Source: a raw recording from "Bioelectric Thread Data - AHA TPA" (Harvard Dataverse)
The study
The authors make fibrin threads seeded with human iPSC-derived cardiomyocytes (WTC-GCaMP6f line), intended to carry excitation between pieces of heart tissue, and test them in culture and in a perfused rat heart.

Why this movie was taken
It is one of several repeated trials, paced or unpaced, on a single preparation, so trials are not independent. Two linear engineered heart tissues (upright bars) are bridged by a thread (crossbar), at day 2 of coupling. The left tissue is stimulated at 1 Hz: 8 trigger pulses, the first at 0.29 s, then every 1.000 s; a stimulus does not imply a response. Left panel: raw fluorescence of the voltage dye di-4-ANEPPS (per the data dictionary). Right panel: -dF/F, 0-5%, black-purple-orange-pale yellow; bright means depolarised, relative to a running 2 s resting baseline, lightly smoothed and damped in dim areas. The 409 frames of 20 ms, each averaged from 1 ms frames, cover the whole recording, 0-8.18 s. Spatial scale is unknown. Motion is not corrected and use of a contraction blocker is not recorded: flicker at edges may be movement, and glow beside tissue may be scattered light.

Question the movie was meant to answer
When and where does the signal change in each tissue and in the thread, and how do these changes relate to one another and to the stimuli?

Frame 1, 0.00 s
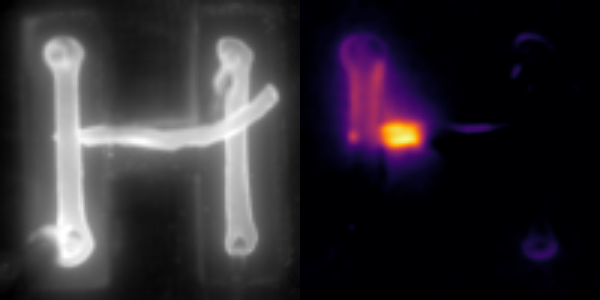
The preparation is a miniature conduction circuit: two engineered heart tissues joined by a fibrin thread seeded with iPSC-derived cardiomyocytes. In such muscle, sodium and calcium currents depolarise each cell, and current passing through gap junctions brings its neighbours to threshold. Fibrin itself does not fire, so active relay across the bridge would need a continuous chain of excitable cells in the thread and electrical contact at both junctions, which may be only partly formed after two days. Pacing the left tissue tests whether excitation enters the thread, crosses it and captures the right tissue.

The circuit is not uniformly at rest, although the first trigger is still 0.29 s away. The di-4-ANEPPS signal indicates depolarisation in the left tissue above the junction and, more strongly, in the adjoining quarter of the thread, while most of the left tissue below the junction is dark. This is probably a spontaneous beat or the response to a stimulus given before recording; one frame cannot show its direction or origin, and a baseline offset at the start of recording could contribute. The thread's greater brightness need not mean a larger action potential, since dye loading and background also scale -dF/F. Farther along, the thread shows only a faint streak. The right tissue has weak rims at its ends, which could be movement or the last recovery of an earlier beat, so one frame does not show whether it has just been excited.

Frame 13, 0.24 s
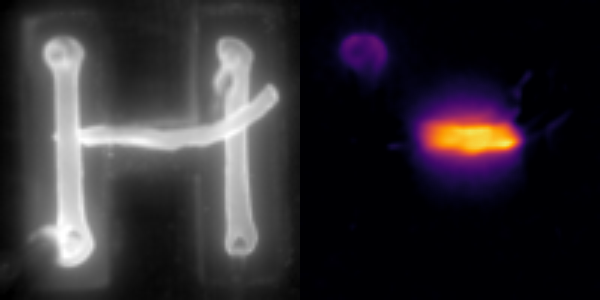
The thread is actively relaying an action potential from the left tissue toward the right one. Its depolarised front advances at a fairly steady pace over roughly two-thirds of the bridge in 0.24 s, and the repolarising tail leaves the left junction at about 0.12 s and follows. A front that travels this far without fading, with recovery behind it, points to cell-to-cell regeneration and makes the baseline offset I suggested earlier an unlikely main cause. Without a spatial scale, the absolute speed cannot be judged, so it says little about how well the thread's cells are coupled.

The left tissue repolarises from the junction toward its upper end, which brightened slightly before fading last. That order fits excitation having ascended from below and entered the thread in passing. All of this precedes the first recorded trigger, so it is spontaneous or follows an unrecorded stimulus. The front is now reaching the right tissue, where faint edge streaks are probably movement and capture is not yet visible.

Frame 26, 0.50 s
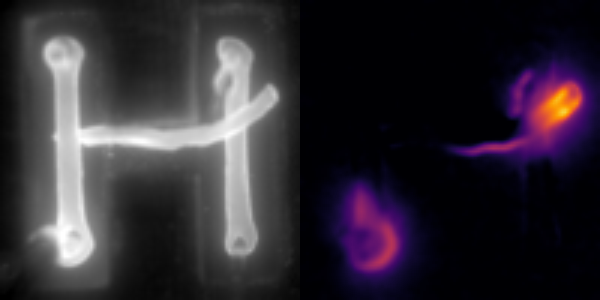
The thread carries the action potential past the right tissue and out to its own free end before the tissue it crosses visibly responds. The front passes the crossing at about 0.30 s and reaches the overhanging tip by about 0.42–0.46 s with repolarisation following behind, while the right tissue's shaft stays dark above and below the crossing. Only at 0.50 s does a weak signal begin to rise in the shaft beside the crossing, the first hint of capture, about 0.2 s after the front went by. Two days of contact may have left few gap junctions there, or the thin thread may charge the larger tissue slowly; incomplete recovery is also possible. The growing fringe on the tissue's upper flap and the thin line left along the thread's lower edge are probably contraction-related movement, although late-recovering cells could explain the line.

Meanwhile the left tissue begins a new beat at its lower end by 0.36 s, about 70 ms after the first trigger. That timing suggests pacing capture, though one beat cannot exclude coincidence. Excitation creeps upward but has not reached the junction, supporting the bottom-to-top route I inferred earlier.

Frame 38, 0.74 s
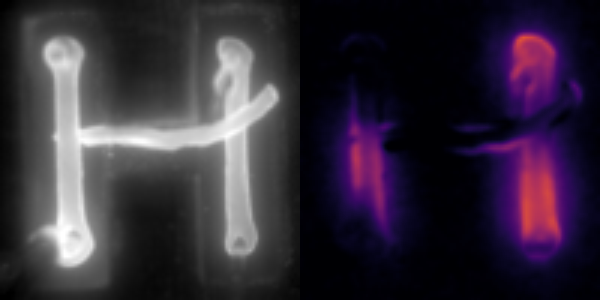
The thread captures the right tissue. Depolarisation is clear in the shaft at the crossing by about 0.52–0.54 s, then spreads both ways, reaching the upper end by about 0.66 s and nearing the lower end at 0.74 s. Cells beside the crossing are already recovering, as expected if they fired first. This beat follows the wave that predates the first trigger; the newer left-tissue beat has not crossed the bridge. Capture lags the front's passage by about 0.2 s, probably because a thin thread with few gap junctions charges a larger tissue slowly. A coincidental spontaneous beat is possible, but its origin at the contact makes this unlikely.

In the left tissue, the new wave reaches the junction by about 0.66–0.70 s and passes it with only a brief slowing, so that its front is just above the junction at 0.74 s while the lower end repolarises. The thread's root, in contrast, has not fired although the muscle beside it is already depolarised. Slow charging through a small contact, or cells in the root not yet recovered from the previous beat, could explain this. The faint signal at the thread's root may be early subthreshold entry or movement.

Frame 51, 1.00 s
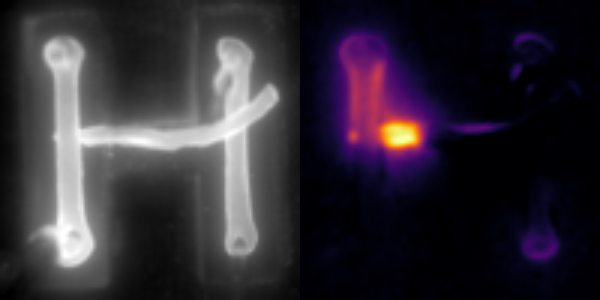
The second beat enters the thread after a delay at the branch. Left-tissue cells above the junction depolarise progressively from about 0.76 s and the upper end follows by 1.00 s, while the tissue below recovers. The thread's root fires only at about 0.88 s, some 0.15 s after the adjoining muscle, and the front then moves steadily along roughly the first quarter of the bridge. The wait therefore belongs to the thread contact rather than to the shaft, which kept conducting past it. Slow charging of the branch point, where one strand must feed both the upper tissue and the thread, could explain it.

The right tissue repolarises outward from the crossing, so cells that fired first recover first; its lower end still holds a faint signal. No new beat has reached it. The persistent mid-thread streak stays put and is probably movement.

This pattern closely matches that at 0.00 s, suggesting a cycle near 1 s: either pacing before the recording or a similar intrinsic rhythm. By the same match, the weak rims seen at the right tissue's ends then were probably partly late repolarisation.

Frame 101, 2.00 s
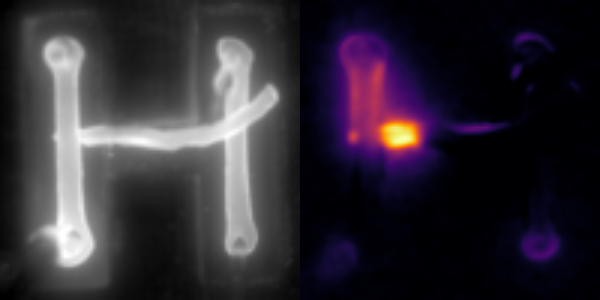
The preparation completes another full cycle and returns to almost its 1.00 s state, so every stimulus so far appears to be conducted through the whole circuit. The second wave runs from the thread's root through mid-bridge (about 1.08 s) and the crossing (1.30 s) to the free tip (1.44 s). The right tissue begins to depolarise on both sides of the crossing at about 1.50 s, again some 0.2 s after the front passed, and recovers outward to its ends. This second capture from the contact makes a coincidental spontaneous beat less likely.

Conduction takes longer than one cycle. If the first trigger launched this wave, the right tissue responds 1.2 s later, just after the second trigger but probably not because of it. Meanwhile, the left tissue's lower end fires again by 1.38 s, following the 1.29 s trigger. That wave climbs past the junction by about 1.73 s but lights the thread's root only near 1.88 s, so the entry delay at the branch is reproducible.

The match also favours pacing before recording began. The thread-edge streaks recur with each beat, consistent with contraction.

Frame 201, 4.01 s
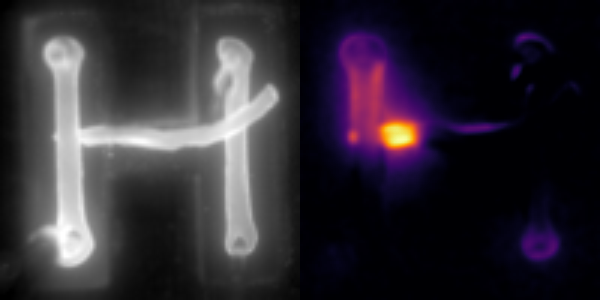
The circuit has settled into stable one-to-one conduction. Left tissue, thread root and right tissue are in nearly the same state at 2.00, 3.01 and 4.01 s, so two more cycles leave no sign of fatigue, a dropped beat or beat-to-beat alternation.

In the cycle from 3.01 s, the thread carries the wave through mid-bridge by about 3.09 s, the crossing by 3.31 s and the free tip by 3.45 s. The right tissue depolarises on both sides of the contact from about 3.51 s, so its capture delay recurs. The left tissue's lower end fires by 3.39 s, after the 3.29 s trigger, and its wave passes the junction by about 3.73 s but fires the thread's root only at about 3.88 s, already extending along the thread by 4.01 s.

This fixed timing favours pacing over a free-running rhythm, which would probably drift. Both contacts are slow yet reliable, probably because weak coupling still leaves enough current and recovery time at 1 Hz. The thread's residual streak shifts from its lower to its upper edge, strengthening the case for contraction.

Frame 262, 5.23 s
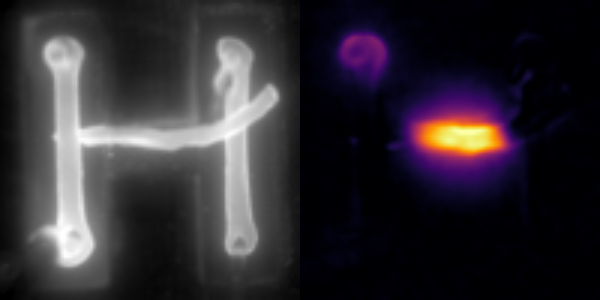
The thread now carries a self-contained action potential. It is depolarised over roughly half to two-thirds of the bridge, with recovered cells behind, resting cells ahead and only the left tissue's upper end still repolarising. With the parent tissue around the root already dark, the thread cannot be lit passively by its neighbour, so its cells must regenerate the wave. The halo around it is probably scattered light.

One more cycle completes one-to-one: the wave reaches the crossing by about 4.31 s and the tip by 4.47 s, and the right tissue fires on both sides of the contact from about 4.52 s, while the left tissue carries the next beat, begun by 4.41 s after the 4.29 s trigger. The two waves coexist without colliding, because both follow the same one-way route and the whole passage lasts longer than one cycle. By 5.03 s the circuit again matches 4.01 s, and 5.23 s sits slightly ahead of 4.21 s, as a 1.00 s period predicts. At 4.83 s both thread edges are lit, so a simple sideways shift cannot be the whole explanation; narrowing or late recovery may contribute.

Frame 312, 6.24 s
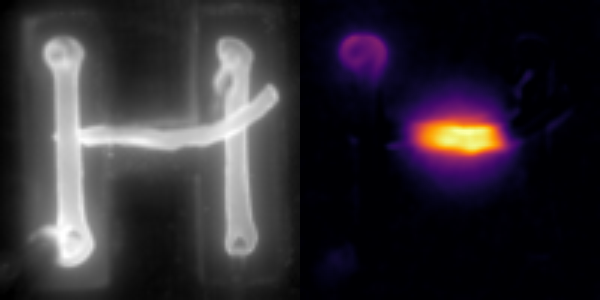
The circuit completes another faithful cycle, and its state again matches one pacing period earlier. The left tissue's lower end fires by 5.39 s, after the 5.29 s trigger, while the thread carries the preceding wave over the crossing. The right tissue fires on both sides of the contact by 5.57 s and recovers outward to its ends.

The thread is not slow muscle. Its front covers distance about 1.4 times faster than the wave climbing the left tissue and about as fast as the wave in the right shaft, so coupling within it is probably no worse than in the tissues. Crossing the bridge still takes about 0.4 s, the largest single share of the passage; the left shaft takes about 0.3 s up to the junction, and the entry and exit contacts nearly 0.2 s each. At 5.89 s the shaft is depolarised above the junction while the thread's root has barely begun, probably because that small contact charges the root slowly.

At 6.07 s a streak lies along the thread's upper edge ahead of the front, yet by 6.24 s the wave fills that stretch normally. Cells still depolarised there would probably have resisted firing, which favours contraction over late recovery.

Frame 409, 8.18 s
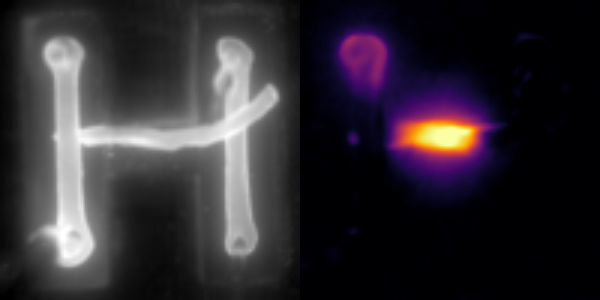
The circuit ends the recording still conducting one-to-one, its state at 8.18 s nearly identical to 7.18 s. The thread carries the previous beat over the crossing by 7.33 s and to its tip by 7.48 s. The right tissue fires on both sides of the contact from about 7.54 s, then recovers outward, its lower end last.

The eighth and final trigger, at 7.29 s, is followed by left-tissue firing from the lower end by 7.42 s. That wave is past the junction at 7.80 s, lights the thread's root by about 7.91 s and is some two-thirds across the bridge when recording stops, so its arrival in the right tissue goes unseen.

The ordered path and nearly constant delays strongly suggest that the left tissue drives the right through the thread, about 1.2 s after each trigger. Over the recording, the delay from trigger to right tissue grew by only about 0.03 s, without failure, perhaps as the cells adapted to the rate. Companion recordings of this preparation argue against a matching intrinsic rhythm: unpaced, its thread waves came irregularly, about 1.1–3.8 s apart, and at 0.5 Hz each trigger was followed by one response in the right tissue after about 0.95 s. Cutting the thread would complete the proof.

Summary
Pacing drives a relay through two junctions. Cardiomyocytes regenerate the action potential from cell to cell, presumably through gap junctions. The left tissue fires from its lower end about 0.1 s after a trigger. Its wave climbs the shaft and passes the thread junction with little slowing, but fires the thread's root only about 0.6 s after the trigger, some 0.15 s behind the adjoining muscle. The thread carries it across the bridge in about 0.4 s, then out along its free overhang. The right tissue fires at the crossing about 1.2 s after the presumed trigger, spreads excitation both ways and recovers outward.

A wave already occupied the thread's root at 0.00 s, before the first trigger (0.29 s). It reached the free tip by 0.46 s and began to excite the right tissue at about 0.50 s. The kymograph shows nine thread waves about 1.00 s apart, the last cut short at 8.18 s, with similar brightness and duration and no dropped beat. The delay from trigger to right tissue lengthened by only about 0.03 s.

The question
The movie answers the timing clearly and causation largely. The order is left lower end, left junction, thread, then right tissue. The left tissue responds to the newest trigger (0.50 s), while the thread and right tissue respond to the preceding cycle (0.74, 1.66, 7.68 s). Matching states at 0.00 and 2.00 s, and the kymograph, show one-to-one timing. At 5.23 s the thread is depolarised while tissue around its root is dark, so thread cells conduct actively.

Thread-to-right transmission is strongly supported by repeated onset at the contact. A matching intrinsic rhythm is unlikely: in companion recordings, unpaced thread waves were irregular (1.1–3.8 s apart), the right tissue fired only after them, and at 0.5 Hz it followed each trigger by about 0.95 s. The last trigger's arrival on the right falls outside the recording. Edge streaks are probably contraction: the thread's outline shifts slightly with each beat.

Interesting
Both contacts add delay: about 0.15 s into the thread and 0.2 s from the thread into the right tissue. The delays are secure; the mechanism is moderately likely. A small source feeding a large load slows or blocks conduction in other cardiac tissue (PMC4217357), and few gap junctions could add to it. Incomplete recovery between beats probably contributes, since at 0.5 Hz both contact delays, the shaft and the bridge were all quicker; other engineered heart tissues also slow as pacing quickens (PMC13710728). Test by imaging connexin 43 and measuring delay as coupling matures or is partly blocked.

The circuit's latency exceeds its cycle at 1 Hz, so two beats travel at once, and pulse and response could be mispaired. The 0.5 Hz recordings support this pairing, because there each response arrives before the next trigger. Faster pacing would show which contact fails first.

The thread captures the right tissue where it crosses, even though its own wave continues to a free end. Capture follows the tip's firing by only about 0.05 s, so reflection of current at that sealed end might help, but this is speculative. Trim the overhang and remeasure the delay; pace the right tissue to learn whether the contact also conducts backwards.

